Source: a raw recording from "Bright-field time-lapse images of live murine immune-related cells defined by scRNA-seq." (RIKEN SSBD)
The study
The depositors filmed single live mouse cells in bright field, isolated them with an automated cell picker and profiled them by single-cell RNA sequencing, which gave each cell its type. One set covers three cell lines (T cell, leukemia, hematopoietic progenitor); the other covers primary peripheral blood mononuclear cells (CD4+ T, CD8+ T and B cells).

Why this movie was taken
It is one of many recordings that pair a cell's appearance over time with its sequenced type, and was not chosen for any event. It shows one primary cell typed as CD8+ T. Greyscale transmitted light, Nikon Ti2-E inverted microscope, 20x objective, one focal plane; there is no reporter, and brightness is optical contrast that depends on focus. 30 frames, 1 min apart, 0 to 29 min. The field is 32 x 32 µm, enlarged 4x (bicubic) from 100 x 100 pixels (0.08 µm per pixel as shown), so fine detail is limited. Contrast is fixed; no frames were dropped or averaged. The crop appears to be re-centred on the cell (inferred), so travel cannot be read. Any other cell in view is of unknown type. No treatment or control is recorded; medium, temperature and substrate are unknown.

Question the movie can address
What do the cell's outline, surface and internal contrast look like over 29 min, and do they change?

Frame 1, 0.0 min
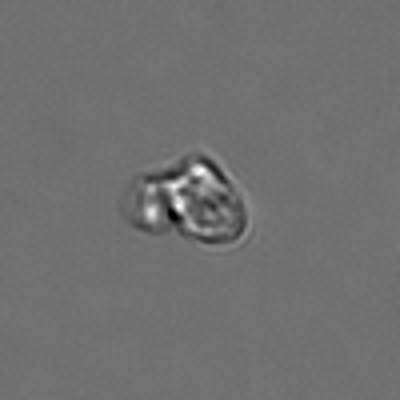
A CD8+ T cell is a small lymphocyte, mostly nucleus, with a thin rim of cytoplasm under a membrane folded into microvilli. Beneath that membrane lies an actin cortex: myosin II tension rounds the cell up, while local actin polymerisation, or pressure where the cortex weakens, pushes out protrusions. In other work, a circulating T cell at rest is nearly spherical, and chemokine, integrin or receptor signals polarise it into an actin-rich front, a nucleus-filled middle and a contractile rear uropod. This recording asks only how much an unlabelled cell remodels itself in half an hour, without a known stimulus.

The cell is already far from a resting sphere. A rounded, angular body about 6–7 µm across, probably filled largely by the nucleus given its mottled interior, joins a smaller, paler lobe across a sharp cleft, for a total length near 10 µm. The lobe's weak, soft edge suggests that it is thinner or sits at another height. I would guess a protrusion or uropod pinched by cortical contraction, but a bleb or a small attached cell or fragment would look similar. One frame cannot tell front from rear; whether the lobe retracts into or exchanges volume with the body should help decide.

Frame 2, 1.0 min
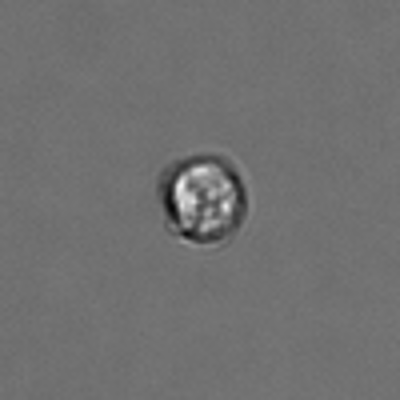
The T cell has lost its two-lobed shape and rounded up within one minute. The paler lobe and its cleft are gone, and the cell is now nearly circular, about 7 µm across instead of 10 µm long. The body lost its angles as the lobe vanished, which favours a protrusion pulled back into the cell: probably actin disassembled in the lobe while myosin II tension across the cortex drew its cytoplasm and spare membrane inward. Retraction on this timescale is plausible for a lymphocyte. The thick, dark rim and brighter, mottled interior fit a taller, more spherical cell that refracts more strongly, though a focus shift could add to this.

A small nub on the flank where the lobe sat, and a faint fringe nearby, may be its remnants. Detachment of a separate cell or fragment, or the lobe tilting out of view above or below the body, remains possible, since no intermediate stage was recorded.

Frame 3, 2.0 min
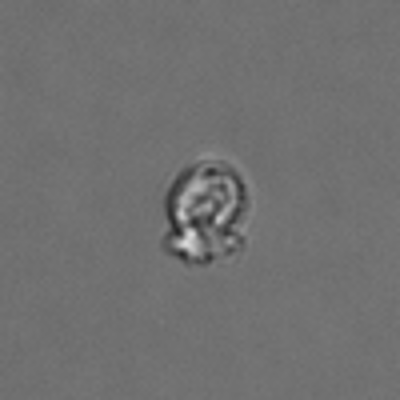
The T cell has broken its symmetry again. Within a minute it has pushed a broad, scalloped skirt, roughly 2–2.5 µm deep, out of one pole, lengthening to nearly 9 µm while the body behind it stays rounded. The skirt spreads on both sides of a notched waist and has several small knobs along its edge. That looks more like actin-driven ruffles, or a cluster of blebs, than a single smooth bleb. The nucleus probably stays in the rounded body, with the cortex contracting at the waist. The paler rim and interior suggest a less spherical cell that has moved cytoplasm into the skirt, although focus may contribute.

The skirt emerges on the side where the small nub sat, so the rounding at 1 min now looks like a pause between protrusions, and loss of a separate fragment becomes less likely. The ruffled form suggests a leading edge, but without readable travel I can't exclude a knobbly uropod.

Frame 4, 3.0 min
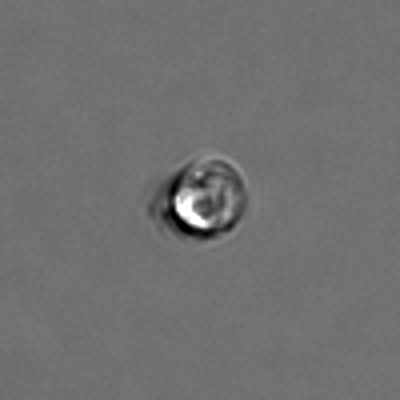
The T cell has rounded up a second time, taking in its scalloped skirt within a minute and leaving a body about 6–6.5 µm across with a smooth edge. Myosin II tension probably outpaced actin assembly in the skirt and pulled its cytoplasm and folded membrane back. The darker rim and very bright interior crescent, both strongest on one side, fit a taller, lopsided cell, though focus also affects them. The cell may instead have tipped, hiding the skirt above or below the body.

The cell has not become fully symmetric: a faint, pointed veil reaches nearly 2 µm from the flank, roughly a quarter-turn from where the skirt projected. Its low contrast suggests a thin sheet, either a new lamellipodium or a remnant of the skirt carried round by rotation. Extension and rounding have now each appeared twice, which favours repeated remodelling over a stable front and uropod, but one-minute sampling can't establish a rhythm.

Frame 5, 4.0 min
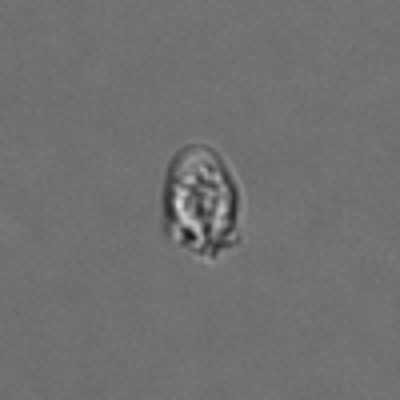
The T cell has polarised for the third time, stretching within a minute from a near-sphere to an oval about 9.5 µm long and 6 µm wide, with two different ends. One end is a smooth, pale dome with little internal texture, probably organelle-poor cytoplasm pushed forward by actin assembly or by pressure behind a weakened cortex. The other is ragged, with short knobs and folds around a dark notch. The mottled middle probably holds the nucleus. The weaker rim and interior contrast fit a flatter cell, though focus or tipping may contribute.

Either end could lead. In other work, polarised T cells have actin-rich ruffles at the front and a uropod at the rear whose contraction needs myosin II (PMC3619129), so the ragged end could be a ruffled front or a contracted rear with gathered membrane, and the dome a pressure-driven front or simply a relaxed pole. Without readable travel, this stays open. The pointed veil is no longer distinct, so it may have been absorbed or carried into the ragged end.

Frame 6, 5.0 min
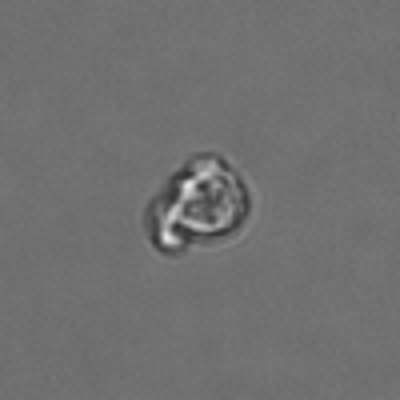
The T cell has swung its long axis instead of rounding up, and its protruding material is now one compact appendage. Within a minute the axis has turned by about 70 degrees, yet the cell still spans about 9 µm, as it did at 4 min. The smooth dome has shrunk to a small pale cap on a rounded body about 6–7 µm across. Near the former ragged end, the scattered knobs have given way to a single blunt lobe about 2 µm wide, set off by a dark cleft. Myosin II contraction may have gathered the folded membrane and cytoplasm into this lobe, as in a uropod, while actin assembly at the dome faltered. The bright centre and firm edge suggest a thick lobe rather than a thin sheet.

A mottled, rounded region within the body is now well outlined and is probably the nucleus, left outside the narrow lobe. The two-lobed form recalls 0 min, but a new bleb or a rotated view of the old ragged end remains possible. Because the cell changed axis without first rounding up, the earlier alternation of extension and rounding looks less regular.

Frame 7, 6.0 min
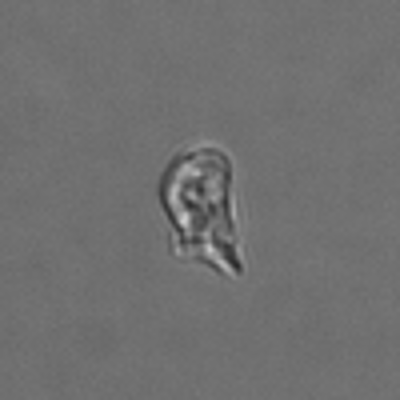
The T cell has stretched into its most clearly polarised form so far, a hand-mirror shape nearly 11 µm long and 6 µm wide. A broad, smooth dome now caps one end, and the body narrows to a tapered tail about 3 µm long at the other. The tail's point and the straight flank running into it suggest a rear under tension, probably a uropod still stuck to the substrate while the body pulls away. A thin protrusion pushed outward by actin would look similar, and travel cannot be read to separate them.

A faint fringe beside the tail may be leftover folded membrane. The mottled material now lies along the long axis, so the nucleus has probably been squeezed lengthwise, though its outline is less distinct than at 5 min. The blunt lobe is gone; it may have been drawn out into this tail, but the tail lies toward the other side of that end, so resorption and a new extension, or rotation, are equally possible. The layout of 4 min has returned, and a narrow tail fits a stretched rear better than a ruffled front, so the dome is now the likelier front, though the layout alone can't prove direction.

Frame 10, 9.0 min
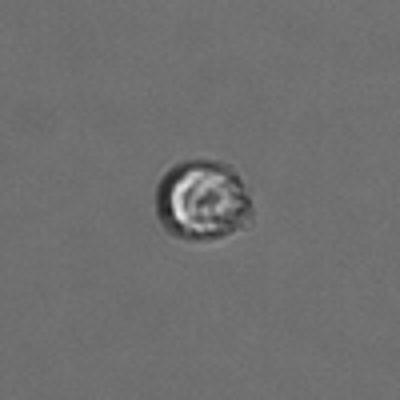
The T cell kept its polarity after withdrawing its tail, then lost its long axis between 8 and 9 min. By 7 min the tail had shortened into an egg-shaped body about 8 µm long, with only a faint fringe at the broad end. If the tail was stuck, it probably let go and myosin II tension pulled it in. By 8 min the cell had stretched again to nearly 9 µm, with a shallow waist on one flank and a small knob trailing from the same end. The waist may mark local cortical contraction or the nucleus shifting lengthwise.

The cell is now a rounded body about 6.5–7 µm across, with a thick rim and bright interior crescent that suggest a taller shape, though focus contributes. Its knobs and a faint veil sit about a quarter-turn from the old tail, so the folded rear may have rotated, or new protrusions formed. The smooth dome held its end from 6 to 8 min, so polarity can outlast single shape changes, more than my 3 min note allowed.

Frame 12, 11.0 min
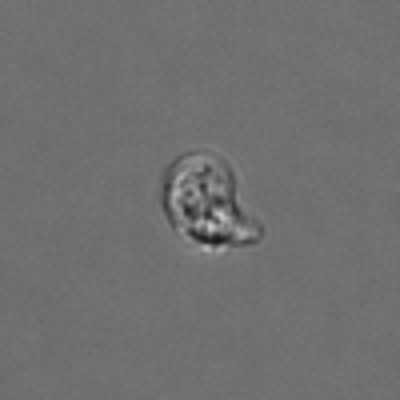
The T cell has rebuilt a polarised shape over two minutes, starting at one end. At 10 min the body was still round, but a thick, knobbly lobe about 3 µm wide bulged beside a dark notch, a quarter-turn from the knobs seen at 9 min, of which only a faint trace remained. Cortical contraction probably gathered cytoplasm and folded membrane there, though pressure-driven blebbing could look the same.

By 11 min the body has lengthened into a smooth, pale dome opposite that region, and a blunt tail about 2 µm long projects sideways from its base. The dome probably reflects cytoplasm spreading forward by actin assembly or pressure. The bent tail suggests a uropod anchored off-axis or a lobe swung round, but a new side protrusion is possible. The weaker rim and redistributed mottling fit a flatter cell with a deformed nucleus, with focus contributing. Here the irregular end formed before the dome was distinct, so rear contraction may help start polarisation.

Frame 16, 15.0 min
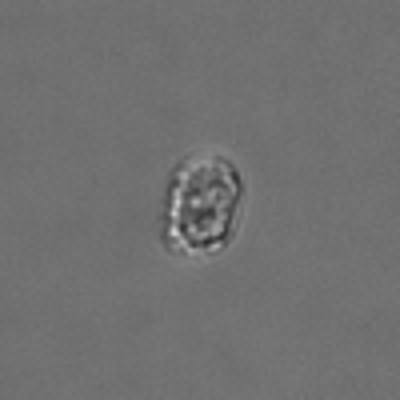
The T cell keeps one folded, irregular end while its opposite end and overall shape keep changing. By 12 min it had withdrawn the bent tail, leaving a compact, strongly refracting body with a short scalloped skirt, so myosin II tension probably drew the tail's cytoplasm in faster than its excess membrane could be smoothed away. At 13 min the body was oval again, with a smooth dome opposite two knobs at the corners of the rear, which could be gathered uropod membrane or small blebs.

By 14 min the dome had flattened and the cell was almost square, its knobs still at the old rear. It is now a smoother oval about 8 by 6 µm, with a pale cap at the former dome end and only a faint fringe behind. The folded end outlasted the dome, which fits a rear that helps preserve polarity, although rotation could disguise changes. The dispersed mottling and weaker rim suggest a flatter cell, or a different focus.

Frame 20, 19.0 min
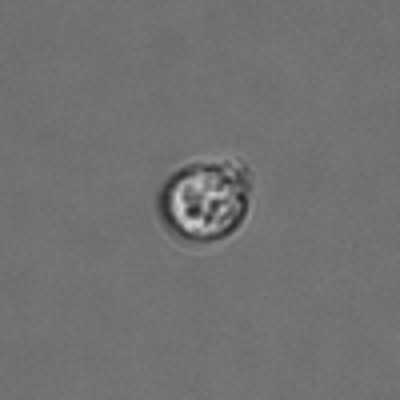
The T cell has rounded, polarised and rounded again in four minutes, and its axis did not stay fixed. At 16 min the old folded end spread into a broad skirt along one flank and the base. Cortical contraction there probably drove cytoplasm into loose membrane, though actin ruffling is possible. By 17 min the skirt was mostly drawn in, leaving a near-sphere with a small knob and a roughened edge on the side away from the old skirt.

By 18 min the cell was about 9 µm long, with a smooth dome turned well away from the 15 min dome and two thick, uneven lobes behind a waist, resembling a uropod gathering membrane. It then withdrew these within a minute. The body is now about 7 by 6.5 µm, its heavy rim and bright interior suggesting a taller cell, with focus contributing.

A small folded tuft now stands on the side where the 18 min dome had been smooth, so it isn't simply what is left of the lobes in place. Either the cell rolled, perhaps while weakly attached, or it made a new protrusion. This weakens my 15 min suggestion that a lasting rear preserves polarity.

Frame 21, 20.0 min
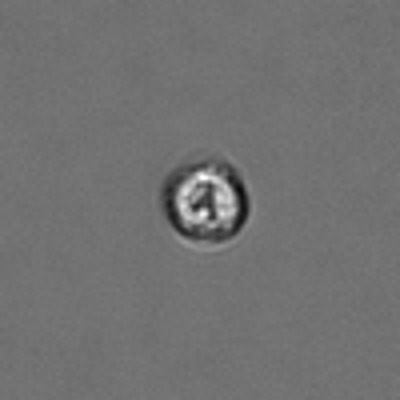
The T cell stays rounded for a second minute and completes the retraction begun after 18 min. It has taken in most of the folded tuft, becoming nearly circular at about 6.5–7 µm across. Myosin II tension around the cortex probably still exceeds local protrusive force, storing the spare membrane as fine folds too small to resolve here. The thicker, darker rim around most of the body suggests a steeper, taller cell, though a focus shift would strengthen it too.

Symmetry is still incomplete: a low peak with a faint veil sits near the former tuft, either its remnant or the start of a new protrusion. Inside, the scattered mottling has given way to a dark, branched figure within a bright ring. This could be dense chromatin or a fold in a nucleus that has turned or relaxed as the cell rounded. Alternatively, the tuft may have rolled above or below the body and now be seen through it, so its loss from the outline does not prove resorption.

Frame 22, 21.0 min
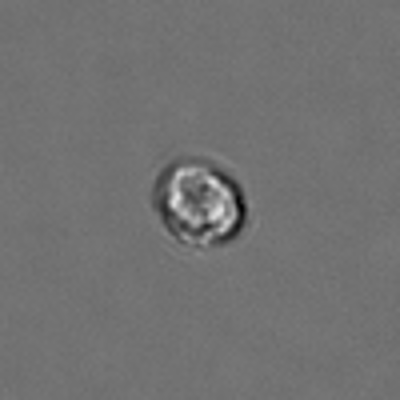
The T cell is leaving its rounded state, and its cortex is now uneven around the edge. A pale crescent about 1 µm deep has spread along one flank, next to where the low peak and veil sat at 20 min, widening the body to about 7.5 µm. Its weak contrast suggests a thin layer of cytoplasm, pushed out by new actin assembly or by pressure where the cortex loosened. It ends in a small step at the flank, as if tension still holds the neighbouring cortex in.

Well round from the crescent, the smooth rim has broken into small knobs and folds, probably spare membrane gathering over a contracting region. This resembles an early version of the dome-and-folded-end layout, though rolling could have brought both features into view. Inside, a scalloped bright outline probably marks the nucleus. The branched dark figure has dispersed within a minute, so it was more likely a transient fold, overlying membrane or an effect of focus than a lasting chromatin landmark.

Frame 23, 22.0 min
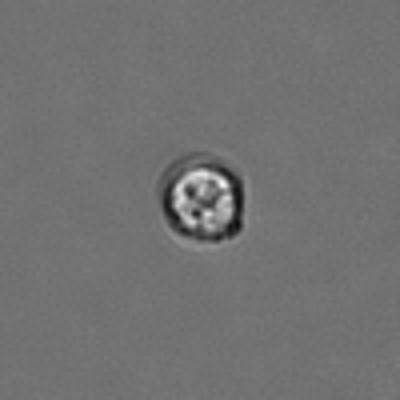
The T cell has tightened its body without withdrawing its pale crescent, so contraction and protrusion probably coexist in different parts of the cortex. The body is about 6.5 µm across and again has a nearly continuous thick rim, now also beneath the crescent. The knobs and folds of 21 min are gone, and a single dark corner stands roughly opposite the crescent, away from most of their old positions. Myosin II tension may have rounded the body and gathered spare membrane there, but the corner could equally be a new fold. The crescent remains about 1 µm deep and faint, more like a thin actin-supported sheet at another height than a pressure-filled bleb, though defocus may exaggerate the separation.

My 21 min statement that the cell was leaving its rounded state was premature: it kept a one-sided protrusion but did not elongate. Several compact dark spots now stand out in the bright interior. They could be chromocentres, the dense heterochromatin clusters typical of mouse nuclei, but granules, overlying folds or focus could produce them too. The scalloped outline I read as the nucleus is no longer distinct.

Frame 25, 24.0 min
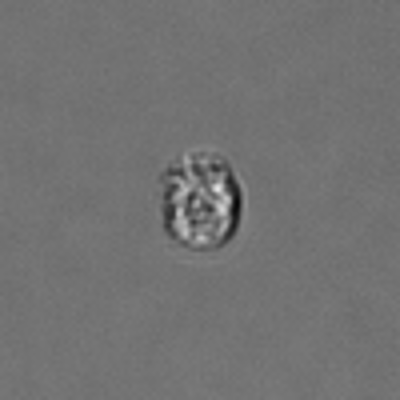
The T cell first absorbed its pale crescent, then polarised again with folds gathering on that same side. At 23 min the body was compact, about 7 by 6.5 µm, with a small knobby bump at one edge of the crescent's former site. Retraction of a thin sheet probably left loose membrane there. By 24 min the cell has lengthened to about 8 by 6 µm: one end is split by a cleft and crossed by ridges that run onto the body, while the opposite end is smooth, pale and rounded. Local cortical contraction probably wrinkles the folded end as cytoplasm moves toward the smooth one, although actin ruffles or rolling could look similar.

This corrects my 21 min reading of the crescent as an early dome, because its side became the folded end. The compact dark spots have also rearranged at each minute, so I now doubt they are simply chromocentres, though nuclear rotation or focus could also move them.

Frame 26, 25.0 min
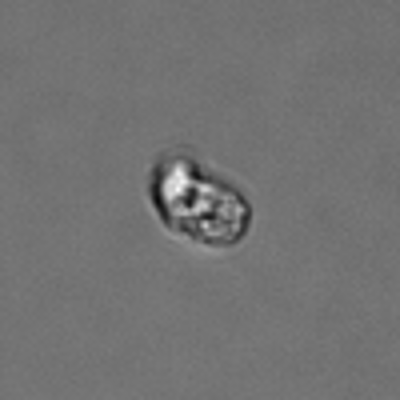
The T cell has kept its elongated form but bent and narrowed it, gathering one end into a thick lobe. Within a minute it has changed from an oval of 8 by 6 µm to a bean shape about 9 µm long and 5 µm wide, with its long axis turned. The lobe is smooth, with a bright interior and heavy rim that suggest thick, organelle-poor cytoplasm, and it meets the body at a concave flank. Myosin II tension along that flank probably bends the cell and forces cytoplasm into the lobe. The ridges and cleft have vanished near the lobe's site, so the folded membrane may have been unfolded to cover it, as in a uropod, but a pressure-driven bleb, new front or rolling cell could look similar.

The mottled, probably nuclear region fills the opposite end. Two compact dark patches lie between it and the lobe: organelles gathered beside the nucleus, a nuclear fold or overlying membrane are all possible, with focus altering their contrast.

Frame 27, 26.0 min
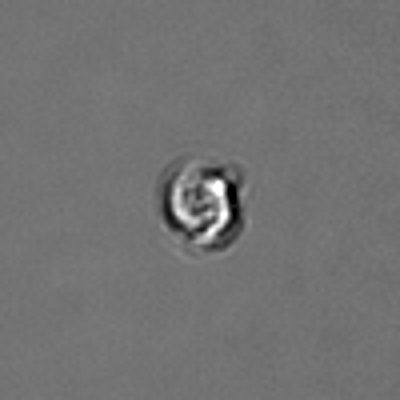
The T cell has pulled in its thick lobe and lost its bend, shortening within a minute from about 9 µm to a compact body roughly 7.5 by 6.5 µm. Myosin II tension probably returned the lobe's cytoplasm to the body faster than the cell could smooth away the extra surface. In keeping with this, a dark groove cuts in from one edge beside a curved bright ridge, and a small knob and a pale flap remain on the flank away from the lobe's former site. The lobe could instead have folded over or under the body, which would also produce the groove. The heavy rim suggests a taller cell, with focus contributing.

The two compact dark patches have given way to a curved, hooked dark figure between bright arcs. It differs from the branched figure of 20 min, so rounding up doesn't simply bring back one internal arrangement. A turned or folded nucleus, overlying membrane or the optics of a tall cell could each produce it, and none of these suggests fixed organelles. The lobe's brief life also weakens my comparison with a stable uropod.

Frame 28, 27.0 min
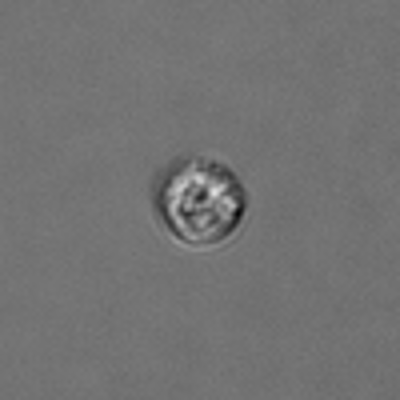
The T cell has finished rounding by smoothing out the surface left over from its lobe. Within a minute the groove, ridge, knob and pale flap have disappeared, leaving a nearly circular body about 7 µm across. Cortical tension has probably evened out around the cell, with spare membrane returning to microvilli and folds too fine to resolve. A speckled stretch of edge may be where some of these are still gathered, although small blebs could look similar.

This rounded state has a much thinner, weaker rim than the one at 26 min, yet the cell covers about the same area. It therefore has not clearly spread, and a shift in height or focus is at least as likely as flattening. That tempers my use of rim strength as a sign of cell height: the rim has tended to be stronger when the cell was rounder, but single frames can break the pattern.

The mottled interior, probably mostly nucleus, now shows one compact dark spot and several irregular patches instead of the hooked figure. Round outlines have therefore come with several different internal patterns, so a nucleus that turns or folds, overlying membrane or focus all remain possible.

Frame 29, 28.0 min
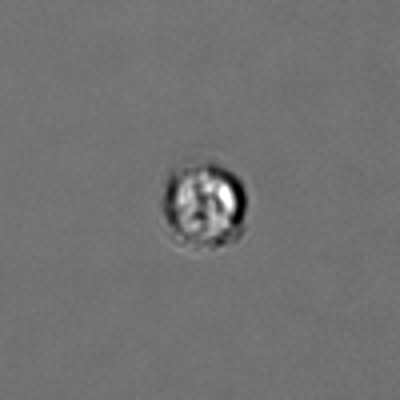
The T cell stays round for a second minute, but its cortex is uneven again: one arc of the edge is loosening into small folds while the rest stays taut. The body is slightly smaller, about 6.5 µm across against 7 µm. A low, scalloped fringe with one dark knob and a pale flap now lines the stretch that was smoothest at 27 min, roughly opposite the old speckled edge. Either spare membrane gathered or ruffled at a new site, or the cell rolled and carried its folds round; small blebs are also possible. It has not elongated, so I wouldn't call this polarisation.

The heavy rim and bright crescent have returned, strongest on one flank. A focus shift alone should affect a symmetric cell evenly, so the body is probably lopsided or tilted, perhaps taller as well.

A branched dark figure has replaced the spot and patches inside, and it resembles the one at 20 min. Both came with a heavy rim, but the equally heavy rim at 26 min enclosed a different, hooked figure. The resemblance could mean that a similar side of the nucleus faces the focal plane again, or only that height and focus happen to match.

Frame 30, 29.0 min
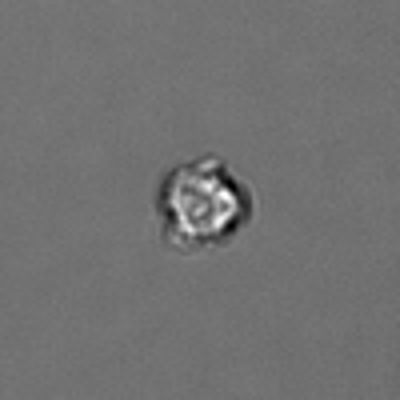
The T cell has broken its roundness at several places at once, instead of setting up one front and one rear. Within a minute its body has become angular, about 6 µm across, and carries a short bright tab, a smooth low cap on the flank that had the heaviest rim at 28 min, and a faint flap near one end of the old folded arc. With these it spans about 7.5 µm. Cortical tension is probably uneven, flattening some stretches while cytoplasm or actin pushes out between them. The smooth cap could be a bleb and the flap folded membrane, but ruffling or rolling could also contribute.

A ring-like figure inside an angular bright outline has replaced the branched one, although parts of the rim remain heavy, which weakens the link I drew at 28 min. The nucleus may be deformed by the cortex, or focus may have shifted.

Over 29 minutes the cell has kept remodelling without settling into a lasting shape or axis; whether it migrated can't be told.

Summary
A CD8+ T cell shapes itself through its actin cortex: myosin II tension rounds it up, actin assembly or internal pressure pushes out protrusions, and folded membrane supplies spare surface. Those molecules are known from other work; the movie shows only the resulting shapes. The cell began as a body joined to a pale lobe, about 10 µm long (0 min), and was nearly round by 1 min. Skirted, domed and lobed forms followed, including a tailed form nearly 11 µm long (6 min). A smooth dome kept its end from 6 to 8 min and a folded end lasted from about 11 to 15 min, but the axis had turned by 18 min. The cell then rounded (19–20 min), put out a pale crescent (21–22 min), elongated with a ridged end (24 min), bent around a thick lobe (25 min) and rounded again (26–27 min). It ended angular, with several small protrusions (29 min). Polarity was probably brief and repeatedly rebuilt, although rolling could account for some of the turning. Which end led can't be told.

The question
The movie answers partly. The outline clearly changes: two-lobed at 0 min, a rounded body with a blunt appendage at 5 min, nearly circular at 20 min, oval at 24 min and angular at 29 min; its length-to-width ratio ranges from about 1.0 to 1.7. The surface also changes, from a tuft on an otherwise smooth edge (19 min) to ridges and a cleft (24 min), then a tab, cap and flap (29 min). Internal contrast changes too, from a well-outlined mottled region (5 min) to dark spots and patches (19 min) and a ring-like figure (29 min). Contrast tends to be stronger when the cell is rounder, as a taller cell would give, but 27 min breaks the pattern, and one focal plane cannot separate nuclear deformation from tilt, height or focus. The movie cannot show migration or a cause, and one cell can't show what is typical. In the same dataset, two other CD8+ T cells also kept remodelling and were usually more elongated, while a B cell stayed round.

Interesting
1. The cell repeatedly gained and lost elongation within a minute. It may be able to polarise but lack a signal that stabilises a front. Human naive T cells can polarise without adhesion, and CCL21 gives them stable polarity (PMC10562802), so weak adhesion alone is a less likely explanation. I'm confident of the shape changes, not of the cause. Faster uncropped imaging on ICAM-1 versus a non-adhesive surface, with and without chemokine, would test this.

2. Folds sometimes appeared before or alongside elongation (10–11, 24 min) and remained after retraction (12 min). Rear contraction may start polarity and leave spare membrane behind. My confidence is low, because rolling looks similar and polarised T cells can also carry actin-rich ruffles at the front (PMC3619129). Imaging F-actin, myosin II and membrane in 3D, with and without blebbistatin (non-phototoxic form), would show the order and whether contraction is needed.

3. A branched dark figure appeared inside the rounded cell at 20 min and again, much alike, at 28 min, but not at 26 or 27 min. It could be a nuclear fold or one face of the nucleus returning to focus. My confidence is low: the internal pattern of the round B cell also rearranges from minute to minute while its outline barely changes, so cortical contraction isn't needed to explain it. Confocal z-stacks with DNA and lamin labels would distinguish these.

